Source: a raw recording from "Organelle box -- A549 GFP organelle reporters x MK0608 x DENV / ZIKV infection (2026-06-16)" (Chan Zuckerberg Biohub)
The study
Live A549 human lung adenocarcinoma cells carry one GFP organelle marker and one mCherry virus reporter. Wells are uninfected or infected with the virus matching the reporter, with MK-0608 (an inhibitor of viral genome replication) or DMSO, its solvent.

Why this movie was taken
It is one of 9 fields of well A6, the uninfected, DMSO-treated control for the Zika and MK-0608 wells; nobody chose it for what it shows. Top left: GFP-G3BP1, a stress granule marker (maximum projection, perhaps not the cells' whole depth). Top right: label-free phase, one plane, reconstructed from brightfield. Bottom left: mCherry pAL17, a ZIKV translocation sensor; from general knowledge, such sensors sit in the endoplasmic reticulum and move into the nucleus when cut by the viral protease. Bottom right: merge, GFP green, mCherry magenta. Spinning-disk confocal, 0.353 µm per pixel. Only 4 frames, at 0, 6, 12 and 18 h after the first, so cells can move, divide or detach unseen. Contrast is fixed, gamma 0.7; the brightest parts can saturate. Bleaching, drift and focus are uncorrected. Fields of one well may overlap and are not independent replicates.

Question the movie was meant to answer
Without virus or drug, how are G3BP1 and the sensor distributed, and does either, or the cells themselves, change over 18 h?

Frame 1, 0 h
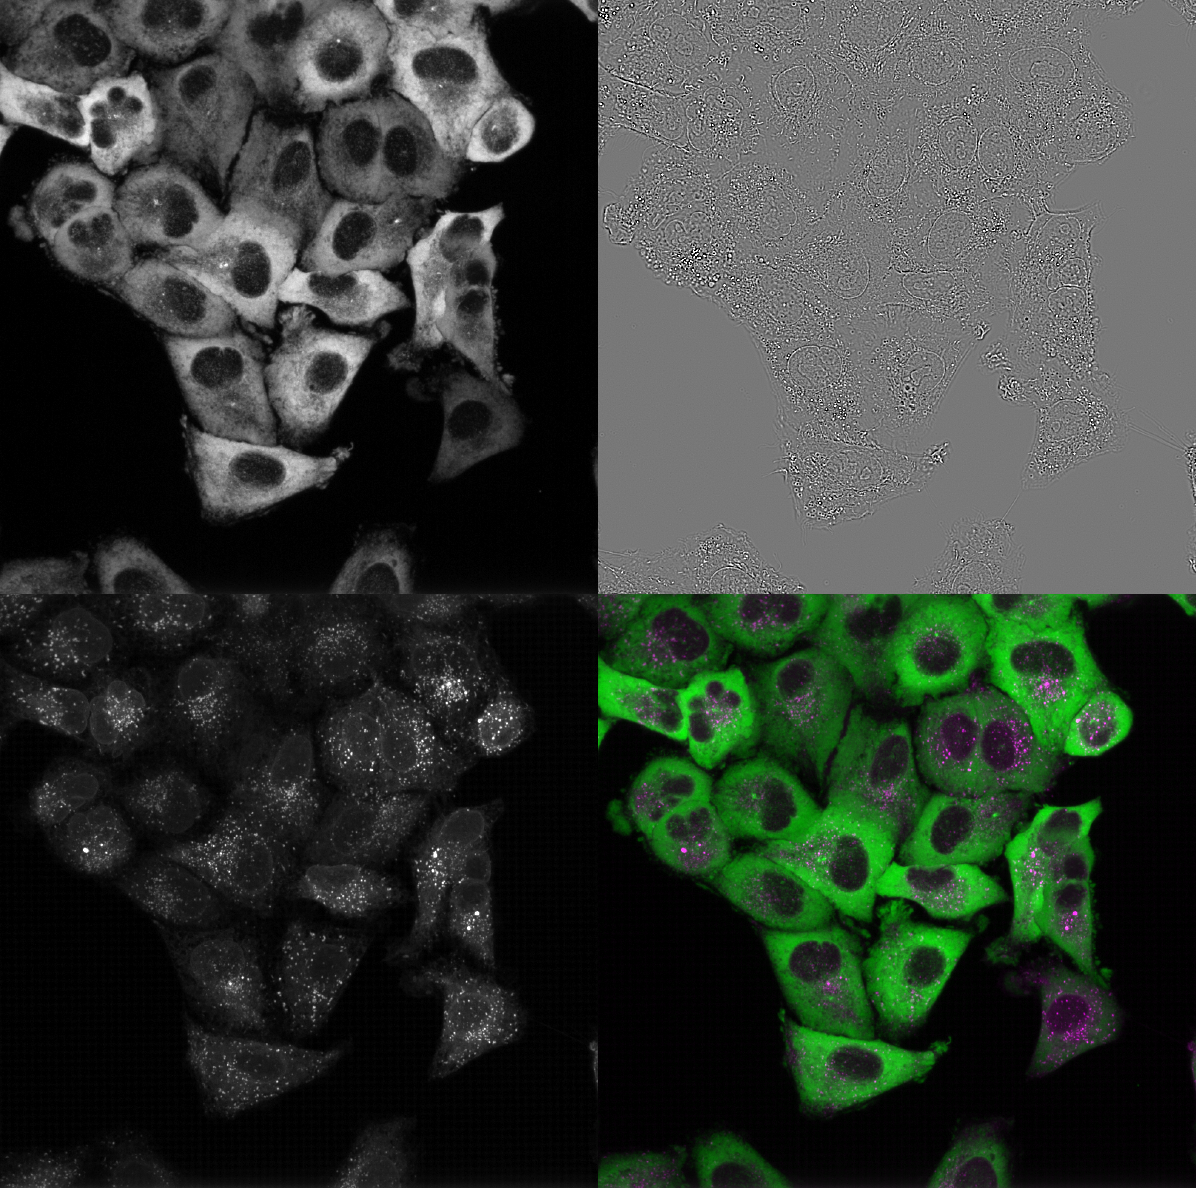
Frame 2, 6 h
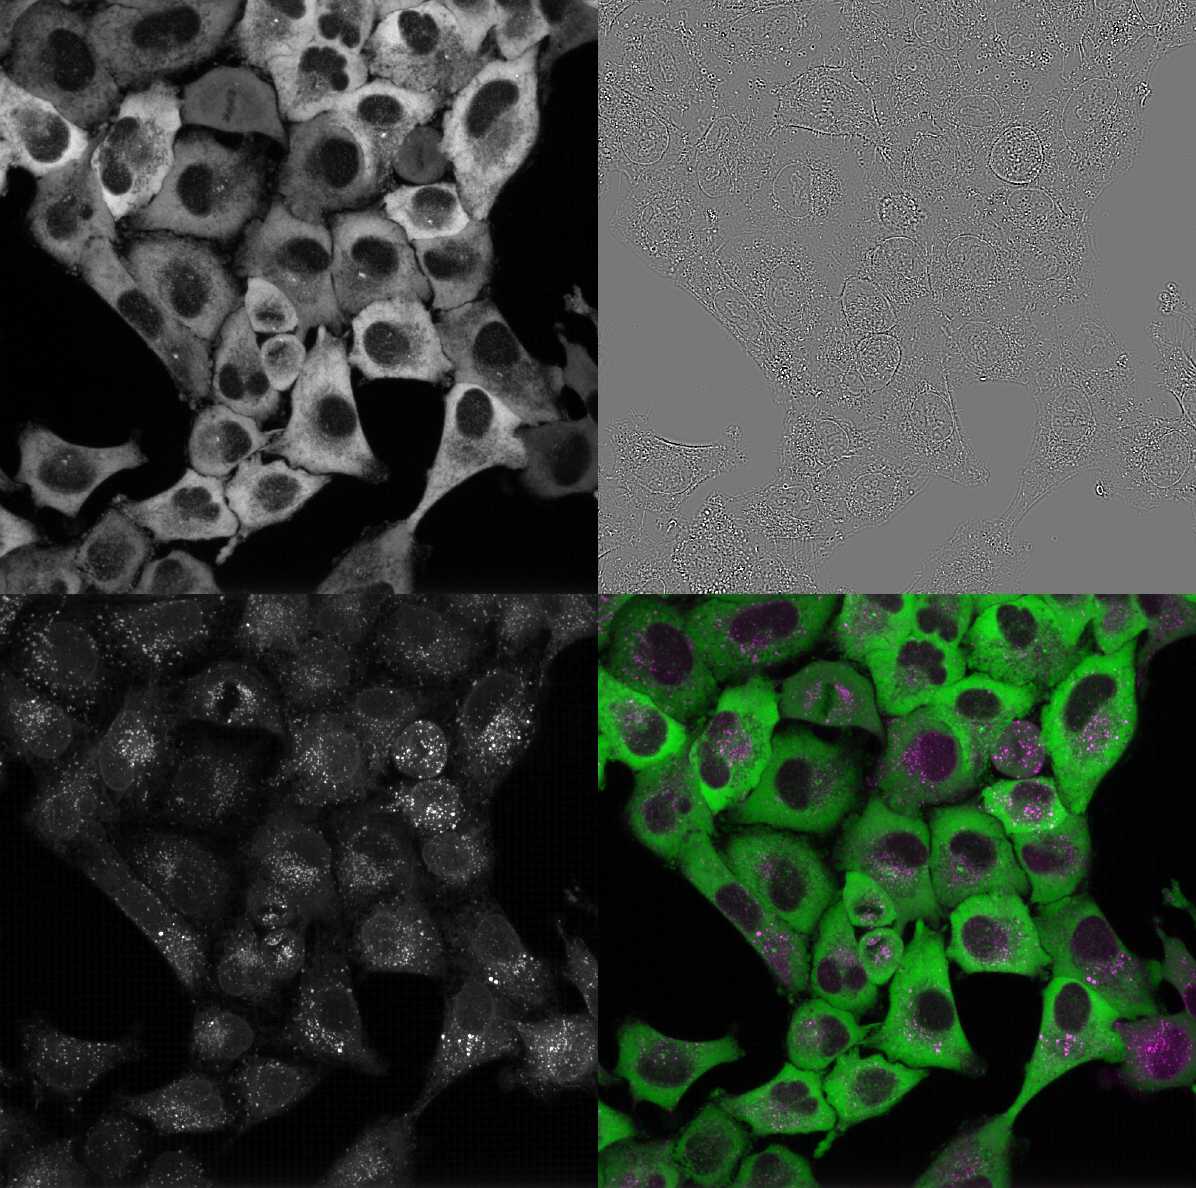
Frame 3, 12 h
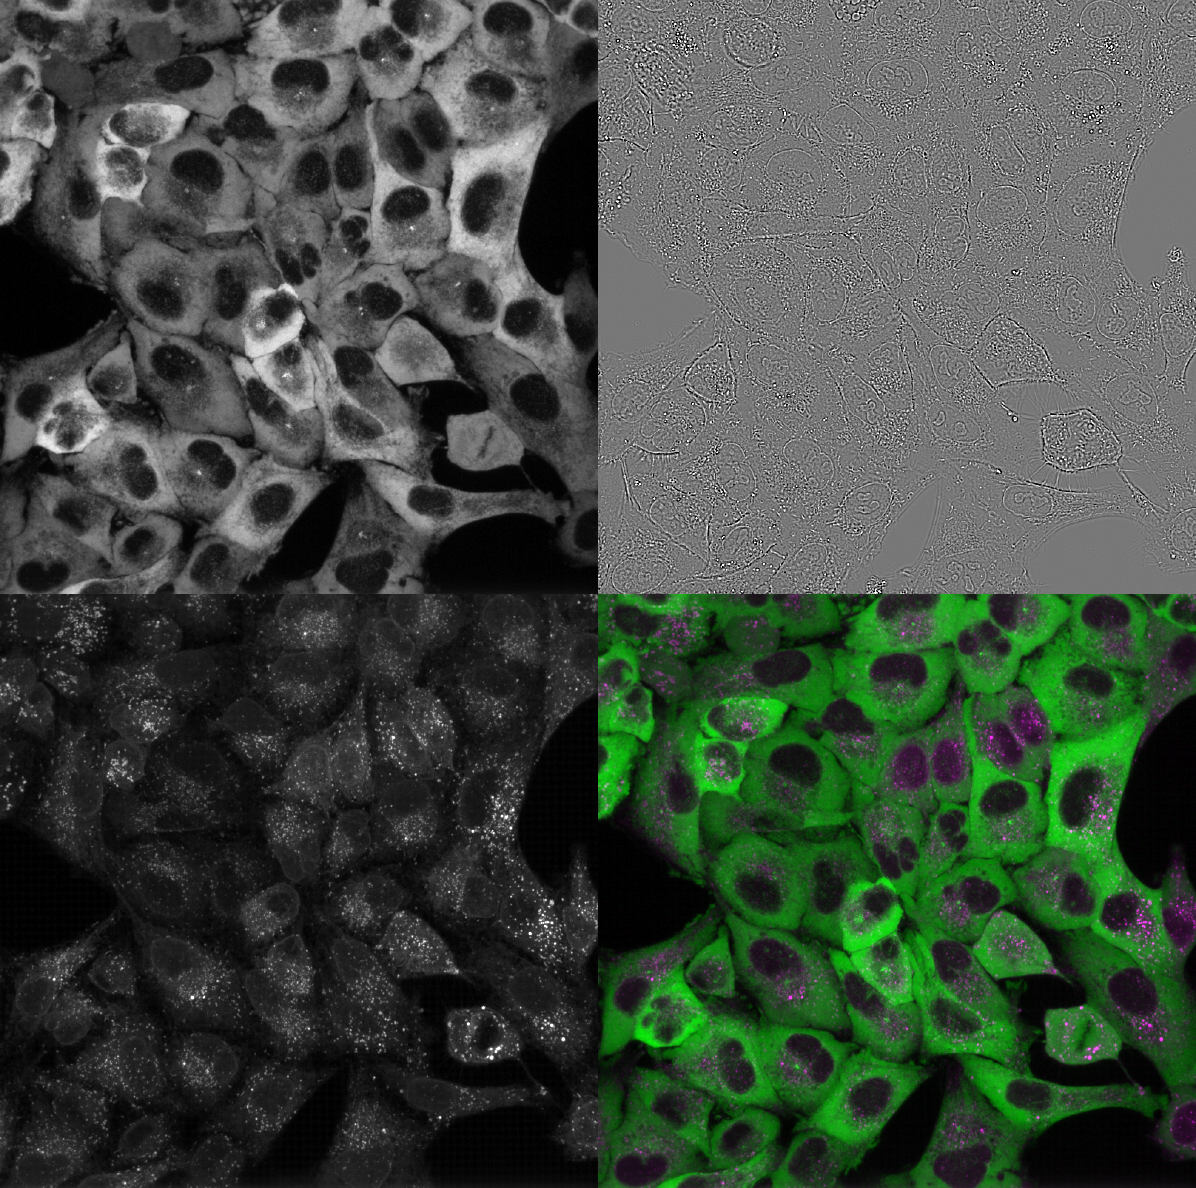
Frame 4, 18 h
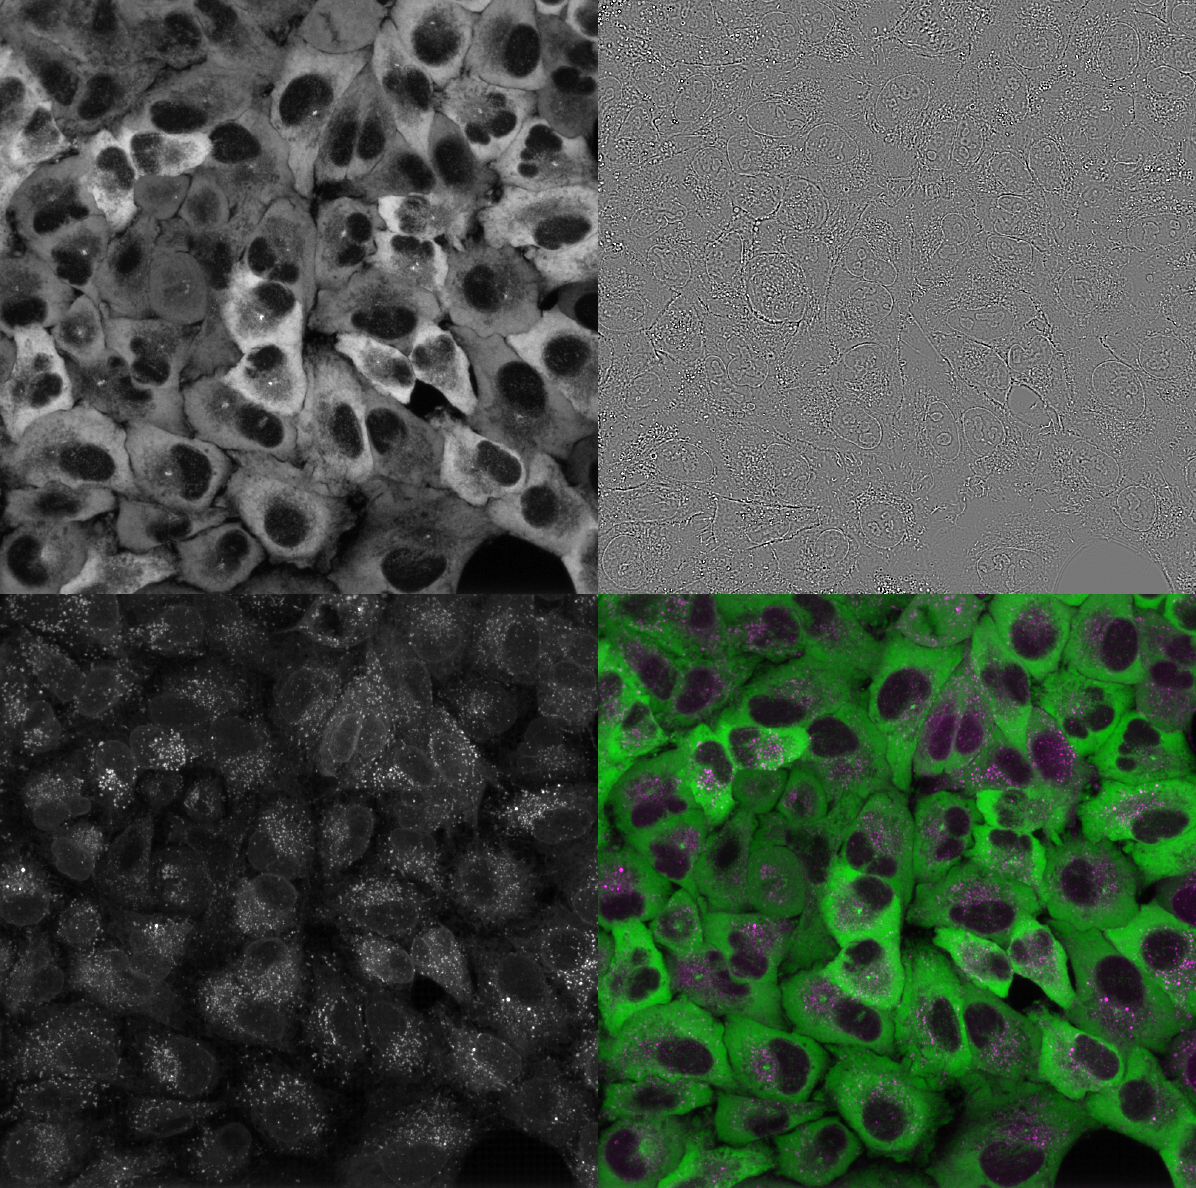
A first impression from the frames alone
A probable small lineage combines low G3BP1 with raised nuclear sensor signal, without virus. Seen: in all four frames, neighbouring cells at about the same place have dim G3BP1 and sensor haze over the nucleus. They go from two to about four cells, with a mitosis at 6 h, and the haze does not clearly intensify. Established: sister cells often keep similar transgene expression. Inference: a heritable expression state may spill sensor into the nucleus, through excess reporter, leaky cleavage, or a truncated fragment carrying the nuclear signal. It matters because such clones would be false positives in a translocation assay. Lineage is not proven at 6 h intervals.

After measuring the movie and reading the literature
Neighbouring uninfected cells share a brighter virus sensor
In an uninfected culture, one small cluster of possibly related cells carries about twice the usual virus sensor in both cytoplasm and nucleus, without the strong move into the nucleus seen in a Zika-infected well.

Kinship needs dense tracking, and the place of the signal needs optical sections; neither exists here. What follows concerns one cluster in one movie, seen as 11 interphase nucleus measurements over four frames.

The cluster is real. Two adjoining cells at 0 h, an interphase cell beside a metaphase cell at 6 h and two pairs at 12 and 18 h occupy about the same place. All 11 nuclei are bright in the sensor channel for their frame (84th-97th percentile), at 56-115 against a median of 36. Saturation and bleaching do not explain this.

It is not the event the sensor was built to report. In 10 of 11 measurements the nucleus-to-cytoplasm ratio is 0.77-1.44; in the Zika-infected field at 12-18 h, 27 of 34 nuclei exceed 1.5, with a median of 3.36. The infected nuclei chosen for high ratio are flat to the edge and their cytoplasm is nearly empty, while the cluster keeps a rim and bright cytoplasm. One cluster nucleus reads 4.06, probably because its ring lies on a neighbour, but I could not correct it.

Whether any sensor is free in these nuclei is unresolved. Beside cells with equal cytoplasmic sensor, the cluster's ratio is higher (median 1.26 against 0.73; 7 of 11 above the matched 90th percentile) and its rim weaker. Beside cells with equally bright nuclei it is ordinary. Each comparison has a selection bias. I favour high expression plus signal from the nuclear envelope and out-of-plane ER, which projection could add, at about 65%, against about 30% for a small soluble fraction.

The G3BP1 claim is weak. Perinuclear GFP ranks from 0.05 to 0.59 in its frame. Across 529 other uninfected measurements GFP and nuclear sensor correlate weakly positively, and bright-sensor nuclei are not enriched among G3BP1-poor cells. A pair in B6_7 is sensor-high and G3BP1-poor, but its two measured ratios, 0.56 and 0.97, show no nuclear excess.

Neighbours in four uninfected fields resemble each other in cytoplasmic sensor and in GFP without this cluster (0.44, 0.41). For nuclear sensor the resemblance fades to 0.10 (p=0.13) when very close neighbours are excluded. Inherited reporter level is therefore plausible; inherited nuclear signal is not shown. Inherited levels are already published with tracking (PMC4274012).

One caution for assay users is supported: a raw nuclear cut-off of 81 passes 8 of the 11 cluster measurements and only 5 of 529 others, whereas a ratio above 1.5 passes 1 of 11, but 81 of 529 others. So neither score alone is clean.

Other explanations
1. A soluble nuclear sensor fraction (leaky cleavage, fragment with nuclear signal, or imperfect anchoring): about 30%, raised after a check. For: excess over cytoplasm-matched cells, weaker rim. Against: ordinary beside other bright nuclei, cytoplasm not emptied, no steady rise (101 falls to 85). Mechanism untested.
2. A linked heritable state of low G3BP1 and high nuclear sensor: about 3%. For: a lower-right cell here (GFP rank 0.04, nuclear sensor 109 at 6 h), B6_7 and C6_0 cells. Against: sensor and GFP correlate weakly positively (0.30), N/C does not follow GFP (0.01), and only 18% of 49 other top-tenth nuclei lie in the lowest GFP quartile, 53% in the highest.
3. Unrelated neighbours: about 25%; not exclusive of the others. No track exists.
4. Merge display: magenta stands out where green is absent. It helps the impression, but the mCherry excess is measured in the raw channel.
5. Stray infection: under 1%; no infected-type N/C or granules.

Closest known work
Nearest: PMC4274012 (opened, passages). Human cells with two integrated fluorescent reporters; expression level is kept in lineages for three to four generations. Same: lineage-like reporter levels in two colours. Differs: dense tracking, no virus sensor or nuclear question. 
PMC9640912 (opened, passages): FlavER, ER-anchored FP-NLS sensor; translocation in infected, not mock, U2OS cells (12 mock cells), scored relative to an ER marker. Differs: no family of high-background cells in the passages read. 
PMC13399571 (opened, passages): nuclear mCherry in uninfected HeLa; untethered protein, no lineages. 
PMC5697845 (search result only) and PMC12336820 (search result only): other protease sensors. 
Left as new: only an unproven example in this particular A549 sensor line.

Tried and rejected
A purely proportional nuclear share, claimed in my first version, is withdrawn: cytoplasm-matched controls contradict it and bright-nucleus controls do not, so it is unresolved. My explanation of the N/C outlier as a dark gap is also withdrawn; a gap-excluding ring left it at 4.06. 
A field-wide inverse link of GFP and nuclear sensor is absent; the one-frame partial correlation (main 0 h, -0.63, p=0.004, n=19) was not significant in later frames. 
Positive control: the translocated set was picked by N/C above 2, so its own ratio is circular; the whole C6_0 12-18 h set (34) is used instead. Segmentation can split lobed nuclei; excluding neighbours within 40 px addresses most of it. P values treat repeated measurements of the same cells as independent and are descriptive. Whole-cell disc totals include neighbours and were not used.

